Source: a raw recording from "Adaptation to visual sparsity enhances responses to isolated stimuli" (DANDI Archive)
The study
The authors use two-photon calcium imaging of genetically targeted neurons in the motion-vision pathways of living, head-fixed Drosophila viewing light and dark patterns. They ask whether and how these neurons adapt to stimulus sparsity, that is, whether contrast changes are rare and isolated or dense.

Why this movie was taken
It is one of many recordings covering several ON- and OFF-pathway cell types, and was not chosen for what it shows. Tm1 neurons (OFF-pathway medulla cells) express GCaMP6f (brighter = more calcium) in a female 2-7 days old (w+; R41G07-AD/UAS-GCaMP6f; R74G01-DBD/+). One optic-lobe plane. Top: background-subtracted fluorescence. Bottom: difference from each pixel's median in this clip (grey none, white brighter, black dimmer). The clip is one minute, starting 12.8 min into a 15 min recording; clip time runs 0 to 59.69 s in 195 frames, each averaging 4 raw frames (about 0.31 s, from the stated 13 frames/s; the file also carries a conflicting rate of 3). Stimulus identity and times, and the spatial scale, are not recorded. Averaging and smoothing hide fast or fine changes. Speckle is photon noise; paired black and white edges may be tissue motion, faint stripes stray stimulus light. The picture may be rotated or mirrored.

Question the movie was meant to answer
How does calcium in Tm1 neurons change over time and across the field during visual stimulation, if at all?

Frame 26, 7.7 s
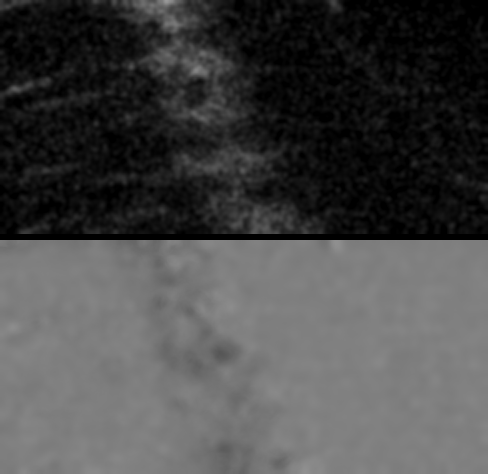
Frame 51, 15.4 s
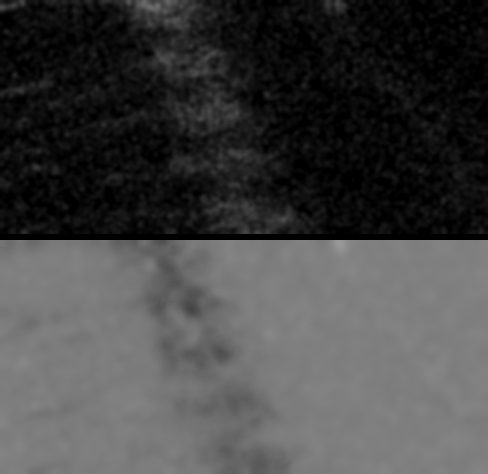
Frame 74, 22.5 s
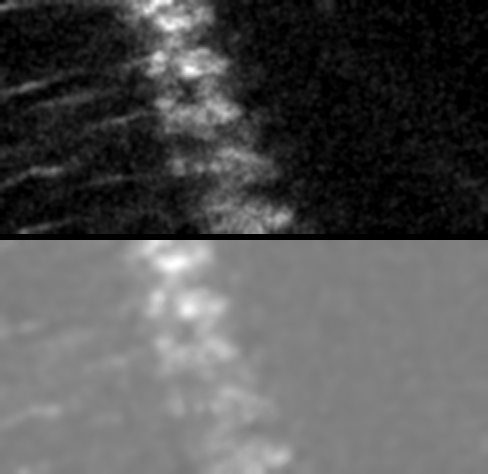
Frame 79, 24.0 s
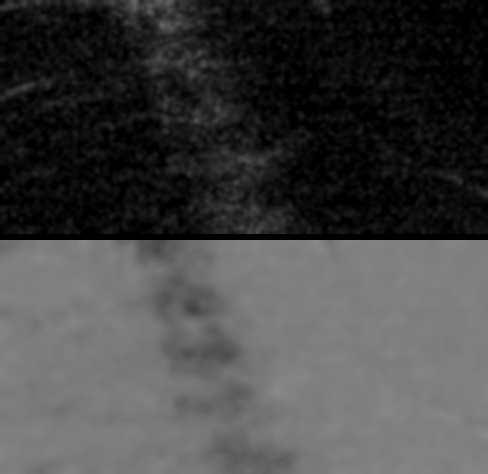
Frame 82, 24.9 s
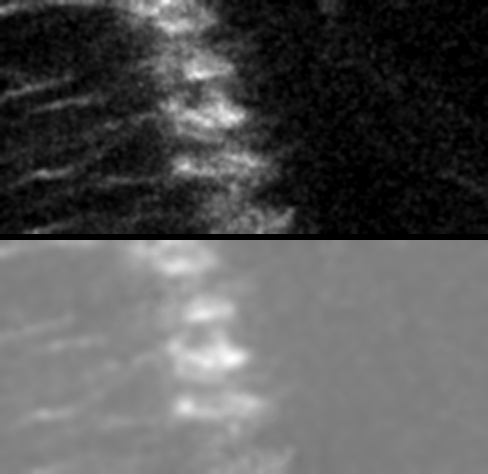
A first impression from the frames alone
The order in which Tm1 columns load calcium reverses across one quiet spell. Seen: up to about 15 s the far end loads first and the first end follows by about one frame (6.8 s far end full and first end low; 13.5 s far half ahead, then 15.1 s only the outermost first end left). From 18.8 s the first end leads in wave after wave (22.2 then 22.5 s; 29.2 then 30.5 s; 54.5 then 56.0 s). The same cells change order, so fixed differences in speed, one-way signalling along the array, bleaching or a focus shift cannot easily explain it. Inference: a moving dark pattern changed direction over the mapped receptive fields. Tm1 is not itself known as direction selective, so the order gives an internal readout of stimulus motion although stimulus times are missing.

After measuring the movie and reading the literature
Calcium wave order flips in fly visual neurons
In one fly, a row of visual neurons lit up from one end in all 10 calcium events of the first 16 seconds and from the other end in all 23 later ones, most likely because the pattern shown to the eye changed direction.

What could not be tested comes first: the file has no stimulus log and only 4-frame averages, so neither alignment to the stimulus nor raw-rate correlation was possible. The order reversal is measured; its cause is inferred.

Tm1 cells repeat once per optic-lobe column, and neighbouring columns serve neighbouring points in space. A pattern crossing the visual field should light the row in sequence, and one crossing the other way should reverse the sequence.

In this one fly, 10 of 10 events up to 16 s run from bottom to top and 23 of 23 from 19.1 s run from top to bottom; without the two weak events, 9 of 9 and 22 of 22. Travel time is about -0.46 s, then +0.34 to +0.40 s, well above the method's floor of about 0.1 s. Both halves of the band agree, and separate neurites to its left reverse as well. Shuffling row order lowers the coherence below every observed value. Scan timing cannot exceed 77 ms or change sign; averaging acts on all pixels alike; there is no projection and the excerpt is continuous; drift is small.

The last bottom-first wave reaches only the lower 60% of the row, and the first wave after two silent seconds starts at the top. This suits a presentation that stopped mid-sweep, but it is a single event, and a fit to the gap alone is ambiguous.

Four of five other movies contain waves in both directions, but only one, in Mi1, has the same dense waves with a single reversal (19 of 19, then 12 of 12 events). A Tm1 and a Mi1 fly each show four sweeps at nearly the same clip times with the same order of signs, which points to the stimulus clock. In that Mi1 fly, seven flicker-like events are near-synchronous. Against a perfect picture, the comparable Tm1 events in the other fly have mixed lags, a third Tm1 movie has only 3 clear sweeps among 9 events, and L1 has none of 17.

A reversal of stimulus motion is the best explanation (~93%). That the pattern was dark is unproven: sparse light and dark patterns both excite these early neurons. Spontaneous waves or self-made image motion are unlikely but not excluded.

The source paper could not be opened. Of the papers opened, PMC8371135 is nearest: it maps confined Tm1 receptive fields, which predict this behaviour. What remains is a clean illustration of retinotopy that can recover relative stimulus direction where logs are missing, not a new property of the neurons.

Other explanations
Scan-line timing: at most one raw frame (77 ms), fixed sign; cannot reverse. It may add to the inequality of the two travel times. ~0%. 
Four-frame averaging, projection or excerpting: single plane, no projection; averaging is common to all pixels and cannot give a lag that changes sign; the excerpt is continuous. ~0%. The authors' motion correction and crop cannot make travelling intensity changes of this size. 
Motion, focus, bleaching: drift tiny; <1%. 
Fixed kinetic differences between columns: cannot change sign; <1%. 
Spontaneous or laterally spreading wave whose direction flips: not excluded inside this movie alone; disfavoured by shared sweep times in two other flies and by the one half-crossed wave (n=1); ~3%. 
Image motion produced by the fly itself, or a display under closed-loop control: not directly tested; unlikely for a head-fixed fly with one reversal and a steady lag; ~3%. 
Same texture replayed backwards or forwards: no match (r 0.42 and 0.35, surrogate 95th percentile 0.54).

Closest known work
Nearest paper opened: PMC8371135 (passages read). Same: GCaMP6f in Tm1 terminals, with spatially confined OFF receptive fields mapped by bars, which predicts that a moving pattern activates columns in order. Differs: no population wave or order reversal in the passages read. 
PMC13211874 (passages read): edges in four directions at 20 deg/s used routinely for identifying T4/T5. Same: sweeps in opposite directions as a standard stimulus. Differs: no Tm1 wave order. 
PMC5582866 and PMC6917495 (abstracts only): T4/T5 are the first direction-selective cells, so inputs such as Tm1 should follow both directions. 
Left as new: only the direct display of the order reversal in this recording, which follows from known retinotopy.

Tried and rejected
Replay of the texture across the switch: no match. Further switches in this movie: none, 23 of 23 later events keep the sign. Quiet spells as the cause: other quiet spells (41-43 s, 49.5-51 s) occur without reversal. L1 as a comparison: 17 events, none coherent. rec_16123848 at 5-18 s as a Tm1 zero-lag control: lags mixed (-0.31 to +0.18 s), so not usable as a clean one. Raw 13 frames/s correlation and stimulus-log alignment: not possible with the supplied data.

